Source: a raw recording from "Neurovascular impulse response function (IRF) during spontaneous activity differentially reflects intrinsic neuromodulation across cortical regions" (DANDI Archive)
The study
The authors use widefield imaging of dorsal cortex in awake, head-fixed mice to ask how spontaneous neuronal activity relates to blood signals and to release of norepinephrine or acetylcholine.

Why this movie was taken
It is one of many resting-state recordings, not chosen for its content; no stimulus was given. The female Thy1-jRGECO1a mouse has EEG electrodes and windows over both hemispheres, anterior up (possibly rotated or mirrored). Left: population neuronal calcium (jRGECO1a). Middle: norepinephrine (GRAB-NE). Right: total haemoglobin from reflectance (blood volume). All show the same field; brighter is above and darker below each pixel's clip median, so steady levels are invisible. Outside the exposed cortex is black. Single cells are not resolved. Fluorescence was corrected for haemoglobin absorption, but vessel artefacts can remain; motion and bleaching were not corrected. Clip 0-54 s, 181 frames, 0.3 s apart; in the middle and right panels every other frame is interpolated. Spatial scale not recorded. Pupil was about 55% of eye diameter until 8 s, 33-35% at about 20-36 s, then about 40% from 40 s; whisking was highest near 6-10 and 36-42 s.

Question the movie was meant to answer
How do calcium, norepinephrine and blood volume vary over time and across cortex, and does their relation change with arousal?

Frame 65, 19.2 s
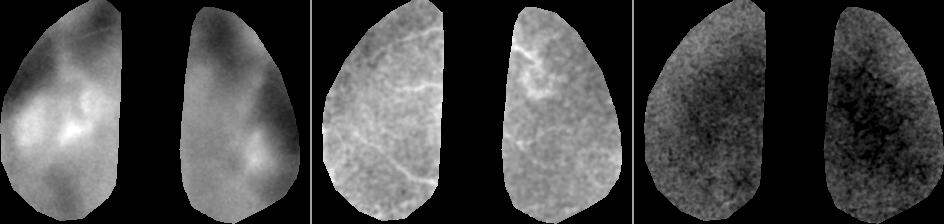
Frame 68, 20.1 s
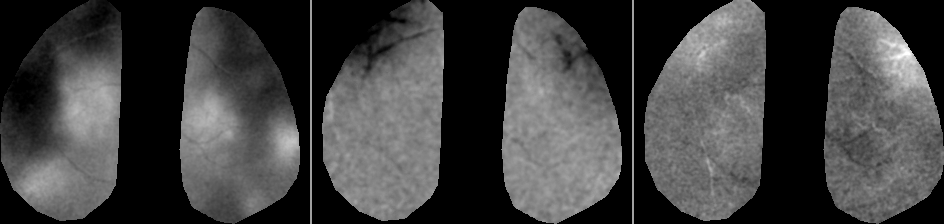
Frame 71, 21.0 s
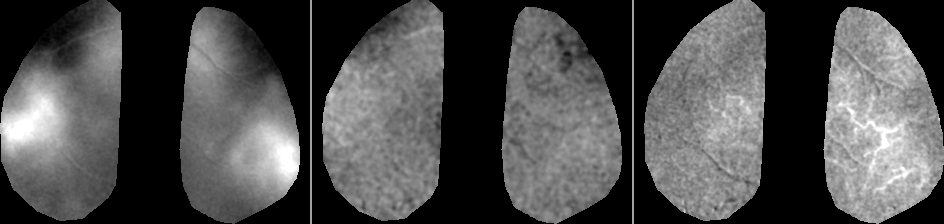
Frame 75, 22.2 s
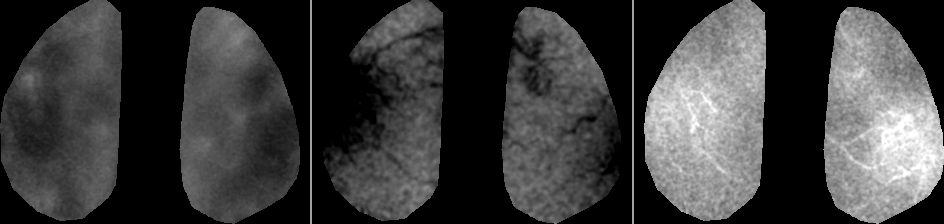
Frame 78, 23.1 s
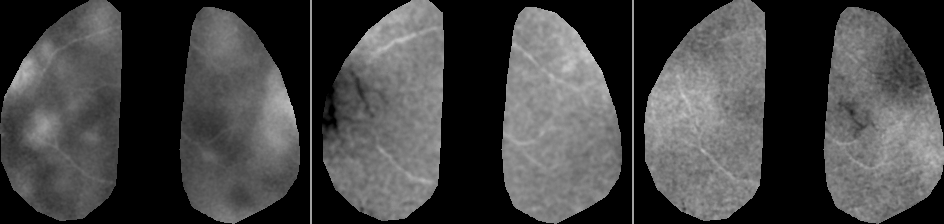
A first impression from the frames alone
Two vessel classes fill and empty out of step, as in an arteriole-then-vein sequence. Seen: the zig-zag tree is darkest at 19.2 s, but the smooth loop stands out dark at 19.8-20.1 s, when the tree is already fading back and beginning to brighten. The tree is brightest at 21.0-21.6 s. The smooth vessel is clearly bright at 22.2 s and still bright at 23.1 s, when the central tree is dark. Similar dissociations occur elsewhere: smooth vessel bright with tree dark at 9.0 and 10.8 s, smooth vessel dark with tree bright at 39.9 s, and smooth vessel bright after the tree has faded at 43.2 s. The notes treat most branching vessels as probable arterioles swinging with tissue. Inference: the smooth vessel may be a draining vein whose volume follows the arterioles by roughly 0.6-1.5 s, so arterial and venous phases could be separated in spontaneous activity. The main caveat is that the smooth vessel also shows paired dark and bright edges at 21.0 and 27.6 s, so small brain shifts could produce part of its signal.

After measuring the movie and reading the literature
Some smooth brain surface vessels change after branching ones
In one resting mouse, four smooth surface vessels changed their blood-volume contrast later than three branching vessels beside them, as expected if arteries swell before veins, but brain movement and the way contrast is measured leave the true delay, and the vessel types, unproven.

The tests that would settle this claim, oxygenation of each vessel and registration of raw frames, could not be run. The direct lag between the two named vessels repeats in none of two other recordings of the same mouse.

What is seen is nevertheless real in this clip. Using measured frames only, the zig-zag tree is darkest relative to its flanks at 18.6 s and brightest at 21.0 s; the smooth loop is darkest at 19.8 s and brightest at 22.2 s. Both fluctuate far more than random lines (sd about 14 against 4). All four other quoted instances have the stated signs, although that at 39.6 s is partly movement. Over the clip, loop contrast follows tree contrast by about 0.7 s, also without the chosen event. Against surrounding tissue, 3 of 3 tree vessels have no lag and 4 of 4 smooth vessels lag by 0.3-0.9 s.

Repetition is partial. In one sister movie 4 of 4 smooth vessels lag tissue significantly; in the other 2 of 4 do, and one tree vessel lags as well. Late vessels appear in 1 of 3 other mice, by weakly sensitive measures. When vessel segments were found automatically, no rule based on edge strength, straightness or midline distance predicted lag significantly.

The size of the delay is not established. Subtracting the flanks makes a delay of 0.2 s look like 0.6-1.2 s. Without subtraction, smooth vessels trail by only 0.02-0.11 s; the order is the same in 3 of 3 movies of this mouse, but tissue light mixed into the vessel pulls these values towards zero. Movement is a serious contributor: motion terms can absorb up to 60% of loop contrast. The bright loop at 21.6-22.8 s is nearly symmetric, which a sideways shift would not readily give.

The likeliest reading, at about 55%, is arterioles first and draining veins after. Vessel identity and the mechanism are inferred from shape, midline origin and general physiology. The record and abstract say nothing about vessel classes; the paper was not available. The nearest opened work, PMC11931294, already separates arteries from midline draining veins in awake unstimulated mice, with arteries peaking first and draining veins falling early around locomotion. What remains here is a one-mouse instance in ongoing activity. It is chiefly a caution that signals near large surface vessels are movement-prone and may be late.

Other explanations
(1) Brain movement, about 20% as main cause. Odd (paired-edge) terms of 3 smooth vessels correlate at 0.70-0.83, and motion regressors absorb up to 60% of loop contrast; double lines dominate PC1 of both sister movies. Against: the loop at 21.6-22.8 s is nearly symmetric (odd term -2 to +8) and lags survive one-component removal in the main movie. That removal is not registration.
(2) Contrast artefact, about 20% as main cause: a slightly slowed copy of tissue, minus tissue, looks strongly delayed. In simulation a 0.2 s delay gives 0.6-1.2 s; zero delay with weak gain gives a late but weak peak (r=0.30) with a strong negative at zero. Unsubtracted lags are only 0.04-0.11 s, though tissue light mixed into the centreline pulls these towards zero. The antisymmetric correlation of the diagonal vessel fits this rival.
(3) Movement-linked emptying of draining veins at 39.6 s: one event, confounded by paired edges.
(4) Different arterial territories: not excluded without oxygenation.
(5) Breathing or heartbeat aliased by 0.6 s sampling: untested.

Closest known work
PMC11931294 (opened, keyword passages), nearest: awake mice without stimulus, widefield HbT, 2343 locomotion events in 40 mice. Artery, vein and midline draining vein chosen by shape and PCA; the artery has the largest rise and peaks first (3.13 vs 3.22 s for the draining vein, p=0.01); draining veins fall before the arterial rise, possibly by compression. Same: midline vessels, artery/vein dissociation in HbT. Differs: averaged on locomotion onset, not ongoing fluctuations. Left as new here: at most one mouse's lag in ongoing activity, with vessel types unproven.
PMC4330110 (could not be opened; seen as a title cited in PMC11785022, opened): arterial and venous blood volume during locomotion; content not read.
PMC3100929 (recalled lead, could not be opened; not used).
PMC12119086 (opened): blood absorption in fluorescence imaging; no vessel lag in passages read.
PMC11177117 (opened): widefield two-fluorescence, two-reflectance system; no vessel lag in passages read.
PMC10152182 (opened): review of widefield haemodynamics; no spontaneous lag in passages read.

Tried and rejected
A check sampled the main movie with traces misplaced by 5 pixels and registered sister movies on uncleaned maps; its vessel lags are discarded and redone in a check (its PC correlation uses no traces and stands).
Against the reading: left tree to left smooth, no significant peak; tree to diagonal not significant (p=0.16); first 12 s, tree to loop mainly negative (about -0.7 at -1.2 to -0.6 s); other6 tree to loop peaks at the edge of the range, 3.6 s (p=0.02), and other5 has a negative -0.52 at -0.6 s; no significant segment rule, Spearman p 0.054-0.96 over 5 movies, with few segments each (6-14).
Vessels and motion components were chosen by eye after seeing the maps; p values are not corrected for the number of comparisons.
PROCESSING: interpolation was excluded. Median subtraction hides static vessels and so artery/vein calibre; it cannot by itself make two vessels differ in timing, but with movement it makes paired edges. Spatial smoothing mixes tissue into vessels. The 54 s excerpt holds few events. Saturation is possible at 40.2-40.8 s only.

